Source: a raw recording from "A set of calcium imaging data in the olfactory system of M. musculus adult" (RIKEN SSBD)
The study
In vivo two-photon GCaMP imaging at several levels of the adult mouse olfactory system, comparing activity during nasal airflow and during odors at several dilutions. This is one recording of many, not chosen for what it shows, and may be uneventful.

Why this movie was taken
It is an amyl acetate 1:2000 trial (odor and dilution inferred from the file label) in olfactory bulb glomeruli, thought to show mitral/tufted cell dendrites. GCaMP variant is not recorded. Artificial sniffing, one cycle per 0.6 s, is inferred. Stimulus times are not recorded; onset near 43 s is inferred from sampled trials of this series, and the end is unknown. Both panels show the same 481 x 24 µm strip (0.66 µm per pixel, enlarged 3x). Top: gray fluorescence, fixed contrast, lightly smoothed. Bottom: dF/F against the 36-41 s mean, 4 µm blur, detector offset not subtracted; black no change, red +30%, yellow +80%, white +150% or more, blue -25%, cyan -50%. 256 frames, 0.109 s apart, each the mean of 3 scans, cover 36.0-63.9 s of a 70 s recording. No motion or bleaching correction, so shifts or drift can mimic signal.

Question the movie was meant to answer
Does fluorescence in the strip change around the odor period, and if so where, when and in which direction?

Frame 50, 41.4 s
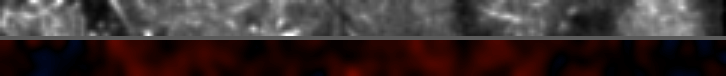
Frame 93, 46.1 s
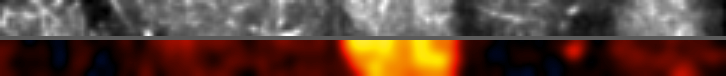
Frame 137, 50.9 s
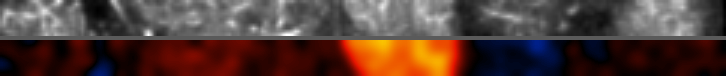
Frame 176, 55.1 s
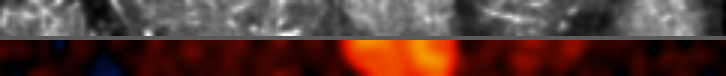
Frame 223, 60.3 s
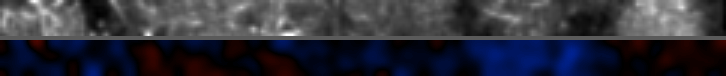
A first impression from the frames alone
Sustained odor drive turns into sniff-by-sniff drive during constant stimulation. Seen: the kymograph climbs over about 1.4 s with little visible sniff pulsing and reaches a near-continuous plateau. It then develops increasingly deep stripes while the mean falls. Notes give swings of about 15% early, 30% by 48-51 s and 24% by 54-55 s. Simple adaptation of sensory input would shrink the mean and the pulses together. Inference: early recurrent or external tufted excitation may sustain depolarization between sniffs, then wane or meet growing inhibition so that each sniff is resolved. Partial indicator saturation early on could imitate this.

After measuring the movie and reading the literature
Sniff pulses deepen while an odor response fades
In one recording of a mouse smelling what should be a steady odor, one smell-processing unit in the brain at first glowed almost continuously, and about two seconds later its glow rose and fell more strongly with each artificial sniff even though its average brightness was starting to fall.

What could not be tested comes first. This is one glomerulus in one odor trial; no repeat, other dilution, receptor-terminal recording or odor delivery trace is available. The one other movie, an airflow trial, is not a replicate: the same glomerulus responded weakly and its pulses shrank with the mean.

During inhaled amyl acetate the middle glomerulus brightens in sniff-sized steps that hardly fall back, reaches a plateau, and then pulses more deeply with each artificial sniff as its average sinks. That is seen. Pulse size rises from 20.1±2.8 to 36.1±1.3 gray units between 44.3-46.1 and 49.7-51.5 s, while the mean falls from 152 to 134. It stops near 50 s, after which pulses shrink with the mean. None of the four other glomeruli shows comparable growth, so airflow, motion and laser did not cause it. Averaging three scans shrinks all pulses alike, and frame sampling does not reproduce the small early pulses.

The main doubt is the calcium indicator. From 46 s on, pulse size follows the mean along one smooth hump, and a moderately saturating curve removes most or all of the later growth. So most cycles do not need a biological change. The exception is the start: among seven cycles with matched peaks, the first two fall by 21 and 14 units and the other five by 23-33. No static curve tested removes that step. But the separation is narrow, two cycles are few, and odor may still have been building up.

My reading, at about 45%, is that drive is nearly continuous at first, because sensory input is near the top of its range or odor lingers between sniffs, and that adaptation brings it into a range where clearance between sniffs is felt. On the raw signal, deconvolution shows between-sniff drive falling to about 50 s, while sniff-peak drive holds until about 51 s and then declines; under strong saturation this split is unreliable. Published work fits: glutamate input loses sniff coherence at higher concentration, notably for esters (PMC8059884), and adaptation resembles a drop in concentration (PMC4672005). The first reader's recurrent-excitation idea is less favored, because blocking multisynaptic excitation left each transient's dynamics intact and tended to enhance tonic signals (PMC8578712). Growing inhibition is untested.

The nearest paper opened is PMC8059884. What remains as new is only the within-trial growth of coupling, in one trial. The likely source paper could not be opened and may show it. I therefore call this a real observation with an open mechanism, and a new case of a known kind. Lower dilutions matched for mean brightness, or receptor-terminal imaging, would decide.

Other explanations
1. Indicator saturation/nonlinearity, about 30% as main cause. For: from 46 s, pulse size against mean is a smooth hump (30 at 149, 37 at 134, 32 at 124, 28 at 112, 17 at 91), as one saturating curve would give; Hill curves with Fmax of 250 or less and n 2-3 remove most or all growth after 46 s, and at 200 or less reverse it. So most cycles are compatible with it. Against: no tested curve removes the first step (1.2-1.5-fold); a state-only readout should fall equally fast from matched peaks, and the first 2 cycles fall more slowly. Block test inconclusive: dF/F rho -0.16, p=0.10; early F rho -0.21, p=0.03, which leans towards saturation.
2. Odor still building at 44-46 s, about 17%. For: the only saturation-proof evidence lies in those cycles. Against: the mean is flat at 153 in the 44.3 and 44.9 s windows, and the small pulses remain at 44.9 s after a linear trend is removed. Not excluded without a delivery trace.
3. Waning recurrent/external tufted excitation or growing inhibition (first reader), about 7%. Against the excitation half: blocking multisynaptic excitation left each transient's dynamics unchanged and tended to reduce adaptation or enhance tonic signals (PMC8578712). The inhibition half is untested.
4. Motion, focus, bleaching or airflow change, about 1%: 4 of 4 neighbors show no comparable growth.

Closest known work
Nearest: PMC8059884 (opened in passages), glomerular glutamate imaging under artificial inhalation. Same: tonic versus inhalation-linked drive; sniff coherence falls with concentration (0.86, 0.75, 0.56), notably for esters; adaptation over a presentation. Differs: coupling is compared across concentrations; the passages I read do not report coupling growing within one presentation. That is all that is left as new, in one trial.
PMC8578712 (opened in passages): drug blockade; tonic and adapting patterns over inhalation trains. Differs: drugs, not time within an odor.
PMC4672005 (opened in passages): mitral/tufted spikes in awake mice; adaptation mimics lower concentration. Differs: spikes, no modulation depth.
PMC8474650 (opened in passages): output adapts more than input. Differs: repeated 3 s pulses, no sniff-locked analysis in the passages read.
PMC3610170 (opened in passages): sniff-locked glomerular signals under anesthesia. Differs: no within-trial deepening in the passages read.
PMC6597857 (opened in passages): single inhalations at 0.25 Hz.
PMC7378796 (opened, one methods passage): respiration locking.
PMC4585128, PMC5951802 (not opened): habituation to prolonged odor.

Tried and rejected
- Display clipping: 0.12% of plateau pixels; rejected.
- Change in airflow rhythm, motion or laser: 4 of 4 neighbors without comparable growth; rejected.
- Three-scan averaging and 5.5 frames per cycle: averaging shrinks every pulse by the same factor, so it cannot create growth; resampling a measured pulse at the real frame times does not give the small early pulses; rejected. The display's spatial smoothing is the same in every frame.
- Excerpt: covers 36.0-63.9 s, so the whole response is included, but it is one trial and the odor times are inferred.
- Static saturation as sole cause: fails for the first step, not excluded after 46 s.
- Block-by-block saturation test: inconclusive, weak lean towards saturation.
- Deconvolution after Hill inversion: decline of between-sniff drive to about 50 s survives mild saturation (Fmax 250-400), but under strong saturation most of it occurs in the first step or is non-physical.
- Phase lag growing from about 60 to 93 degrees: not pursued; slope and pulse shape can shift it.

